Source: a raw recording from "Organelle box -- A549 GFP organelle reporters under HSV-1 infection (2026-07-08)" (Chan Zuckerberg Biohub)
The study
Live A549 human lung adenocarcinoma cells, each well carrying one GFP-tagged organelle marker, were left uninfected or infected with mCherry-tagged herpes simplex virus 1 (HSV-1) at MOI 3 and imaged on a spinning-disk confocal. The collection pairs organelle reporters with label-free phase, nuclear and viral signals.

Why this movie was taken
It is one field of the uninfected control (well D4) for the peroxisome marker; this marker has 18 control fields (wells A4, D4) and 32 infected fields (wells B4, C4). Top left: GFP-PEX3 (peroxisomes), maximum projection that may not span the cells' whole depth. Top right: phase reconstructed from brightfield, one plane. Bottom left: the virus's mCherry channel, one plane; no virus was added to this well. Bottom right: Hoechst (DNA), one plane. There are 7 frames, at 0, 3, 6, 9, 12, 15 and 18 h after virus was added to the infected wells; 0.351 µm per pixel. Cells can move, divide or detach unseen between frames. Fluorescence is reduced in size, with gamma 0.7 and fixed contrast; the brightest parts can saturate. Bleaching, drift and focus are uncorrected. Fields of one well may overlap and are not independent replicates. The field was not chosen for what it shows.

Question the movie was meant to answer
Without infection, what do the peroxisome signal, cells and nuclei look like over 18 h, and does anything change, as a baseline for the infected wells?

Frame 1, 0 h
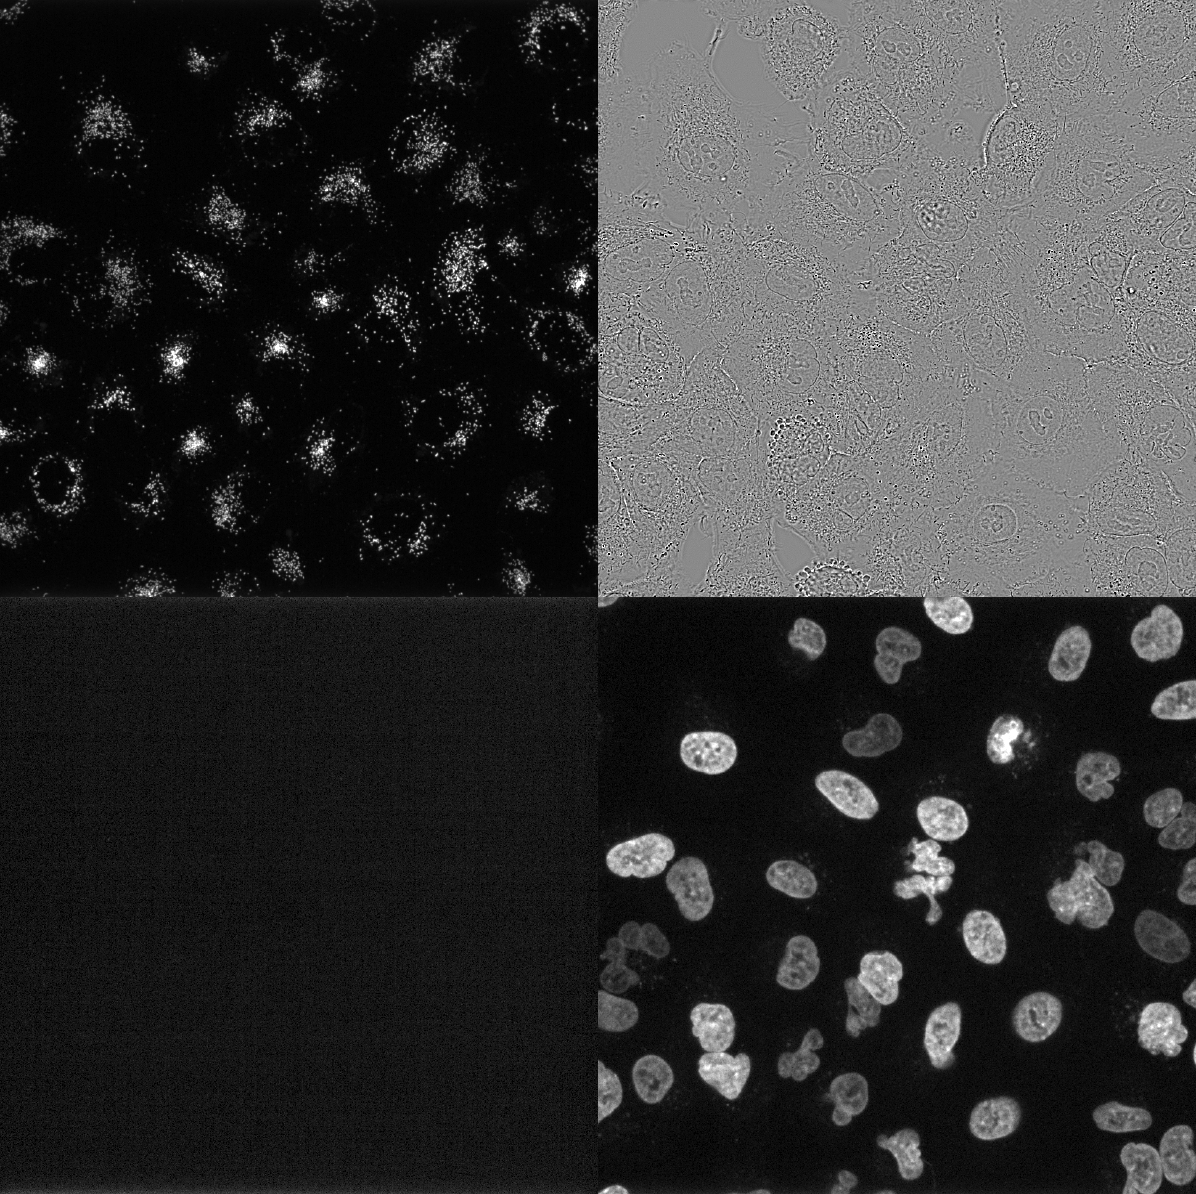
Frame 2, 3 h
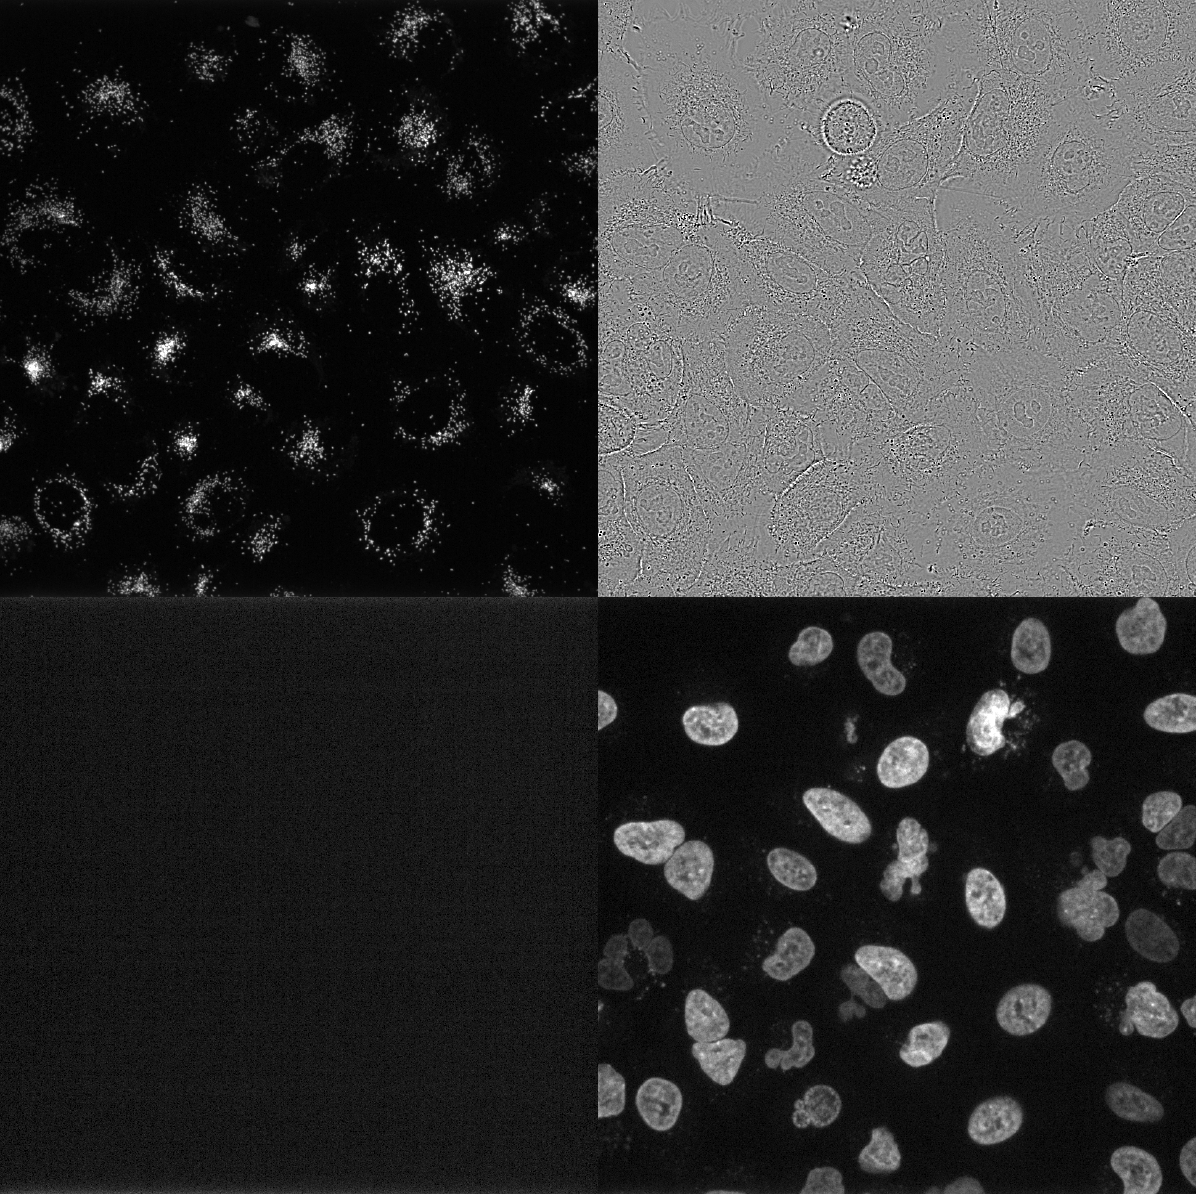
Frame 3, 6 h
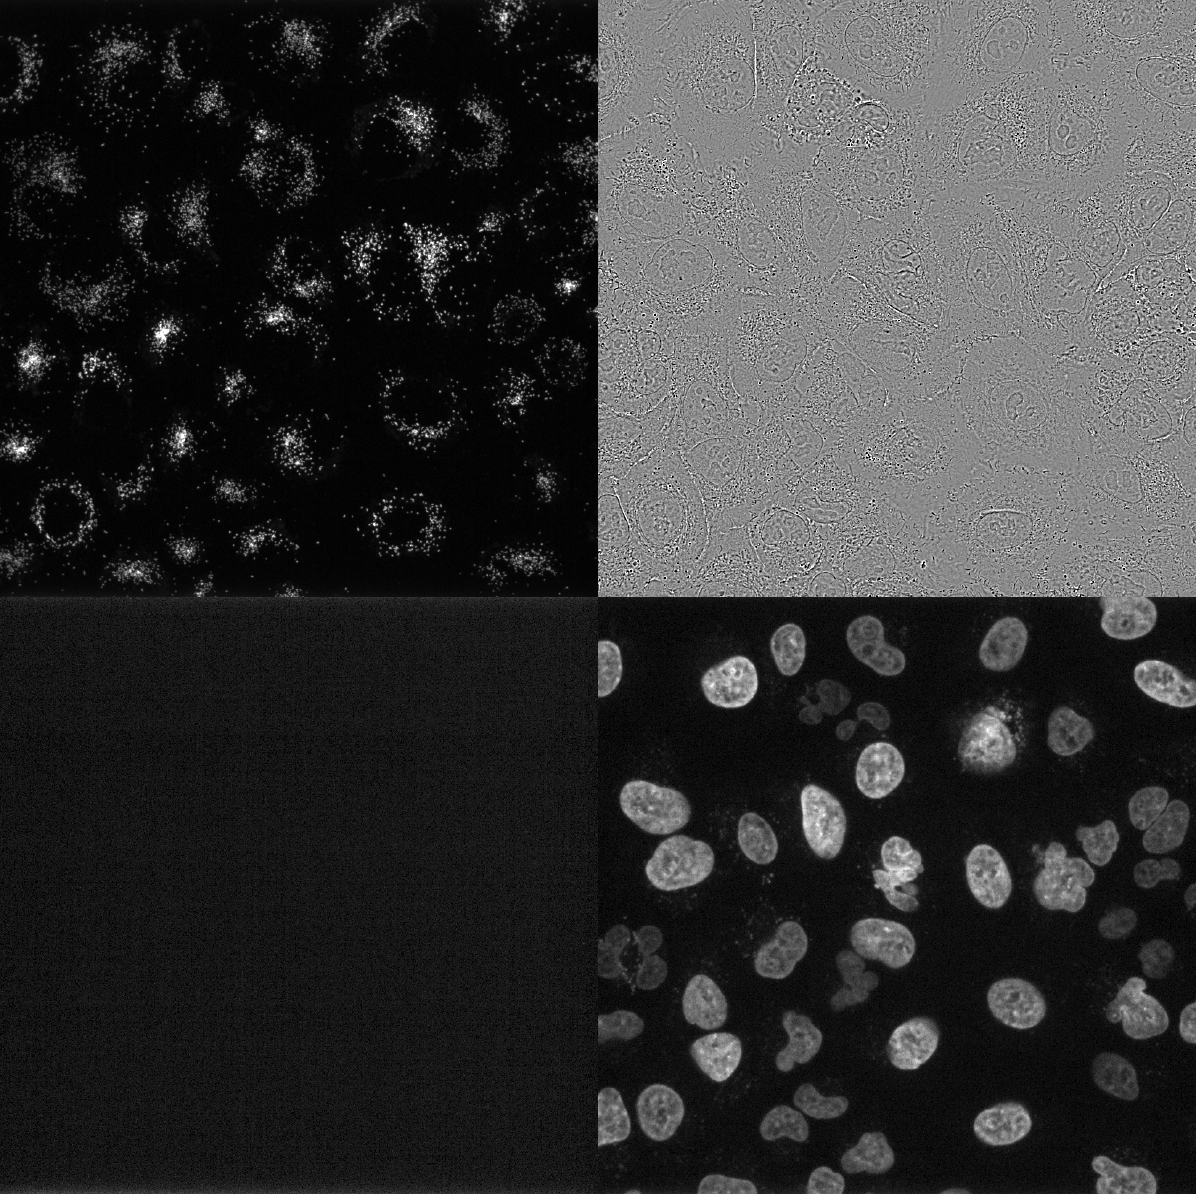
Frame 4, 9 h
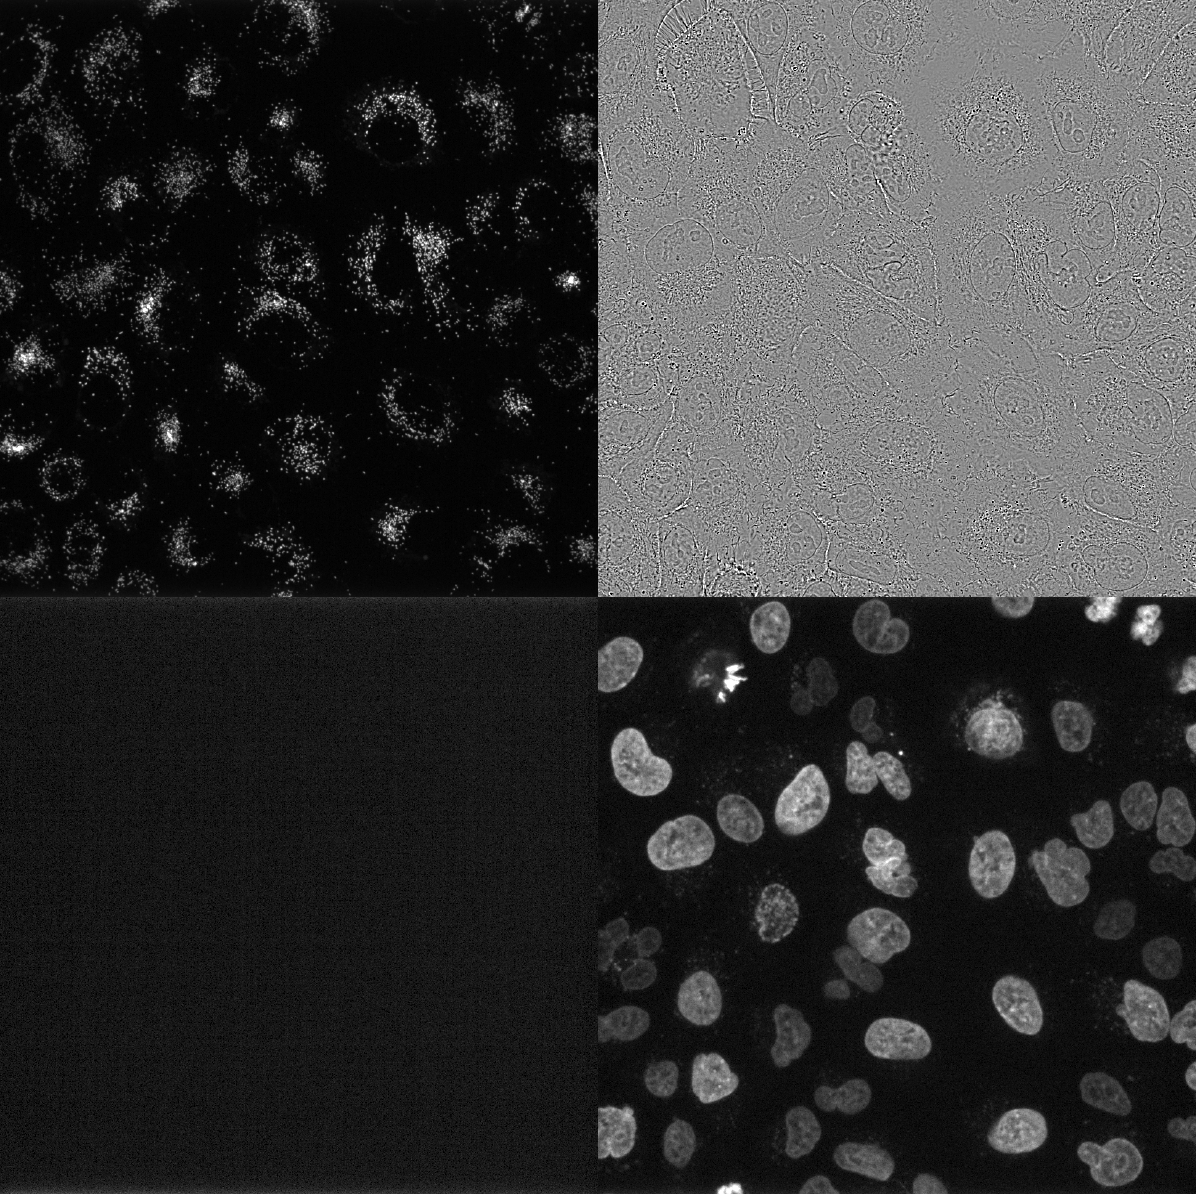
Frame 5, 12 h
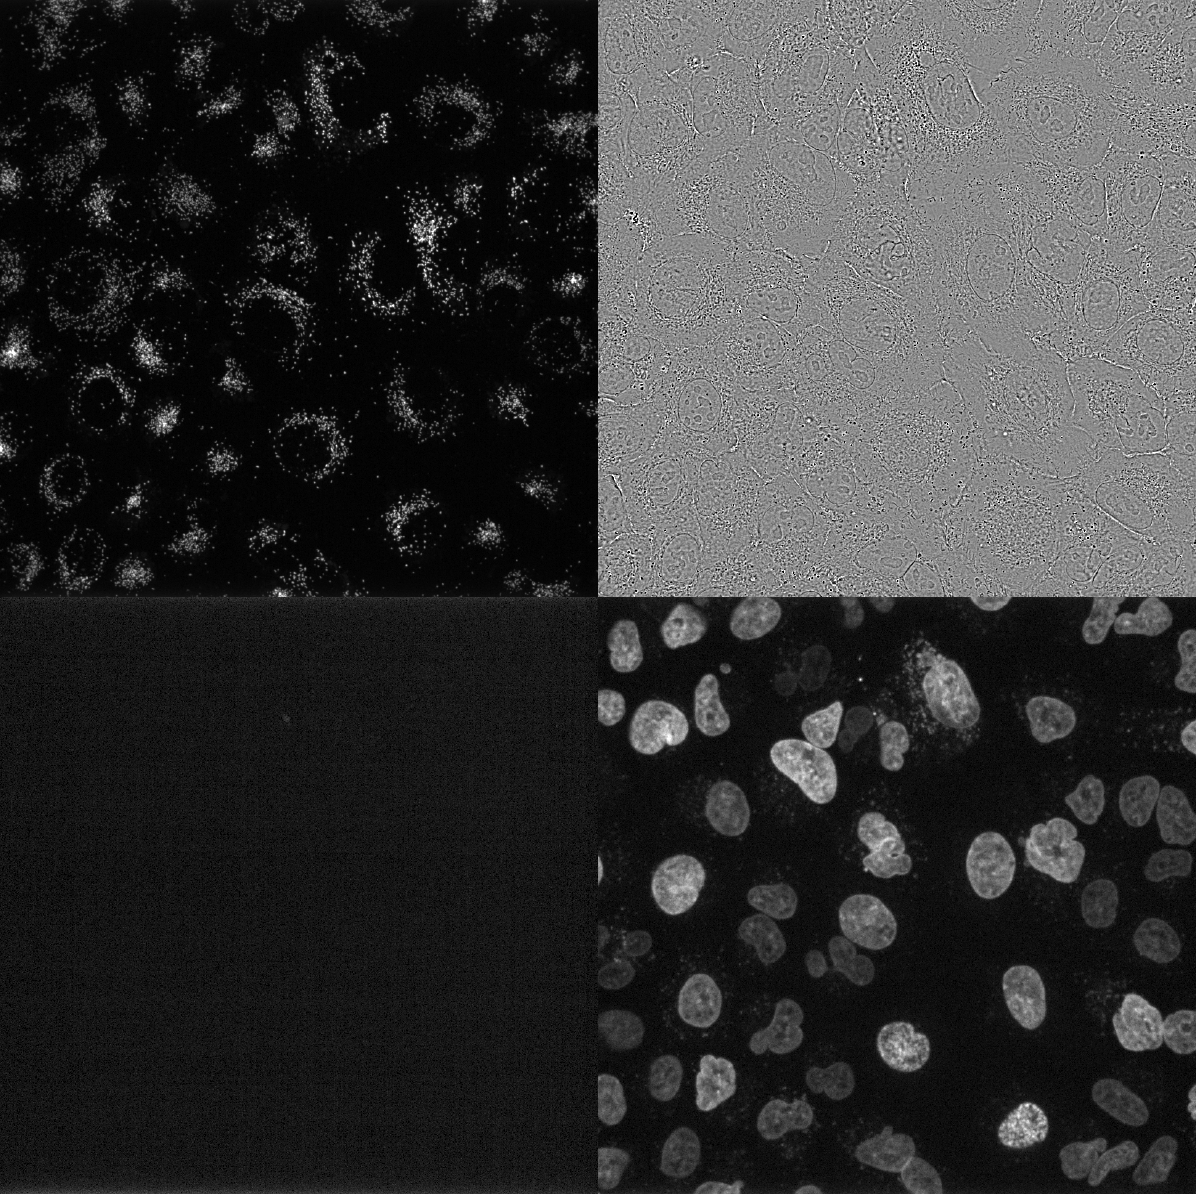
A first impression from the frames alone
Uninfected cells accumulate cytoplasmic Hoechst-positive specks over 18 h. Fine Hoechst specks lie near a few nuclei early and are scattered through much of the layer by 18 h, while nuclear Hoechst tends to dim. The earlier analysis put the rise at roughly three- to sevenfold above noise in all four control fields, so it is not confined to this field. Possible sources are dye trapped in lysosomes, mitochondrial nucleoids becoming visible, DNA debris taken up by cells, or mycoplasma. It matters because extranuclear DNA-dye signal in infected wells could be misread as viral DNA or cGAS-stimulating DNA.

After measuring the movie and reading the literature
Faint DNA-dye specks build up in healthy cells
In all four uninfected fields measured, faint dots outside the nucleus, seen with a live DNA dye, became about twice as common per cell over 18 hours; what the dots are was not tested.

No available test can say what these specks are: there is no organelle marker, dye-free well, non-imaged well or mycoplasma result. What is seen is simpler. In uninfected A549 cells the space outside the nucleus is nearly dark in the Hoechst channel at 0 h, apart from small clusters beside some nuclei; by 18 h fine specks surround many of them. Noise-corrected specks per cell rose in 4 of 4 control fields, 1.4- to 2.7-fold between the first two and last two frames, averaging 2.1-fold (1.4-3.2). Nuclei with at least three specks went from 52 of 143 to 169 of 252. Cells were not followed individually.

Two parts of the first reading need narrowing. 'Three- to sevenfold' mixes in cell growth: nuclei in the main field rose from 44 to 73, and per-area counts rise fivefold where per-cell counts rise threefold. And a steady climb holds in only 1 of 4 fields; the other three step up between 3 and 6 h and then plateau or fluctuate.

Could imaging have made it? Hoechst is a single plane, so projection is not the cause, but focus and cell height could be. Specks peak at 6 and 12 h in well A4, when nuclear texture is lowest. Still, the rise survives texture-matched frames in 4 of 4 fields, and artificial specks were not recovered better late. GFP leakage and fixed pixels were tested and do not explain it. Size reduction and gamma limit apparent size, and 3 h sampling hides transfer events.

The cause is inference. Specks are about 0.9 µm in apparent size and densest near nuclei, compatible with endolysosomes holding dye or debris, or with mitochondrial nucleoids. Summed nuclear Hoechst changes by at most 30% while nuclei increase 1.5- to 2.1-fold, compatible with dilution among daughters. Against acid trapping, protonated Hoechst fluoresces poorly. Against a purely perinuclear source, specks far from nuclei also rose in A4_7, though not lastingly in A4_5; mycoplasma is unlikely but not excluded.

Two of two infected fields showed almost no rise (1.04- and 1.14-fold), but their nuclei are altered and lose much more Hoechst. The caution about misreading specks as viral DNA is reasonable; these fields do not show such build-up during infection.

The record does not report the specks. The nearest paper opened, PMC12270630, already describes cytoplasmic Hoechst spots as a source of false positives. What remains is a modest time course in another cell line, from 4 of 18 control fields.

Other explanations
Probabilities are for the main cause.
1. Mitochondrial nucleoids becoming visible, about 20%. For: small, perinuclear; DNA dyes such as DAPI label nucleoids in live cells. Against: slightly larger than PEX3 spots and far fewer than hundreds per cell, though one plane and a strict threshold could explain this.
2. Change of focus, cell height or crowding, about 15%. For: specks co-vary with texture in A4 and 3 of 4 fields plateau after 6 h. Against: texture-matched comparisons still rise in 4 of 4 fields. One plane cannot exclude a cell-shape change, and cells grow crowded.
3. Blue autofluorescence or light-induced change, about 12%. Not testable here.
4. Mycoplasma, about 5%. For: specks more than 45 px from nuclei rose in A4_7 (10 per 100,000 px at 0 h; 83 at 12 h, 27 at 15 h, 48 at 18 h) and in small remaining areas of the D4 fields. Against: no lasting rise there in A4_5 (7.4 to 2.6), little rise in 2 of 2 infected fields. Far from nuclei is not the same as cell-free. PCR needed.
5. Noise, camera pattern or GFP leak as the whole effect, under 3%.
Uptake of dying-cell debris is included in the best guess: a bright speckled cell at 0-9 h is followed by a speck-filled cell there at 12-18 h in the main field (a check picture), but 3 h gaps prevent proof, and a two-nucleus cell in D4_7 is speck-rich from 0 h. The rise without the top 10% of cells shows that such cells are not the whole effect.

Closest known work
NEAREST: PMC12270630 (opened, passages): Hoechst-stained MDA-MB-231 cells keep many extranuclear spots after mycoplasma treatment, ascribed to cytoplasmic DNA. Same: fine cytoplasmic Hoechst spots that could be misread. Differs: end-point, another cell line. Left as new: only the 18 h time course in live A549 and its per-cell size.
PMC11468280 (opened, passages): Hoechst 33342 in multi-day live imaging, limited dye running short at low dose; no specks in passages read.
PMC3599614 (opened, passages): one Hoechst application over 6 h in neurons, described as specific to nuclear chromatin; no growing specks in passages read.
PMC6143240 (opened, passages): live nucleoid labelling by SYBR Gold; cites DAPI and other DNA dyes for nucleoids. Hoechst was its nuclear counterstain.
PMC7674423 (opened, passages): Hoechst fluorescence depends on protonation and membrane; bacteria and solution.
PMC4916289 (opened, passages): Hoechst-labelled stem cells; passages returned did not describe specks.
PMC6952905 (not opened, abstract only): Hoechst/DAPI staining as a mycoplasma test.

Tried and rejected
A noise-scaled threshold was dropped because noise rises with background. Speck-triggered phase and mCherry averages showed no consistent phase structure and only weak mCherry excess (z 1.9-4.2), not interpreted. Specks lie within 2 px of a PEX3 spot slightly more often than shifted controls (main 18 h 0.097 vs 0.052; A4_5 18 h 0.172 vs 0.073), but Hoechst at PEX3 spots is flat, so shared perinuclear location is simplest. Rows of specks at main 12 h were enlarged and no camera grid was seen; the Fourier test was uninformative. Speck density and nuclear brightness correlate inconsistently (r -0.15 to 0.68). The field-overlap test in a check found only tiny corner matches at its minimum overlap and is uninformative. My first draft called specks far from cells constant, using one field; a check shows a rise in A4_7, now reported.

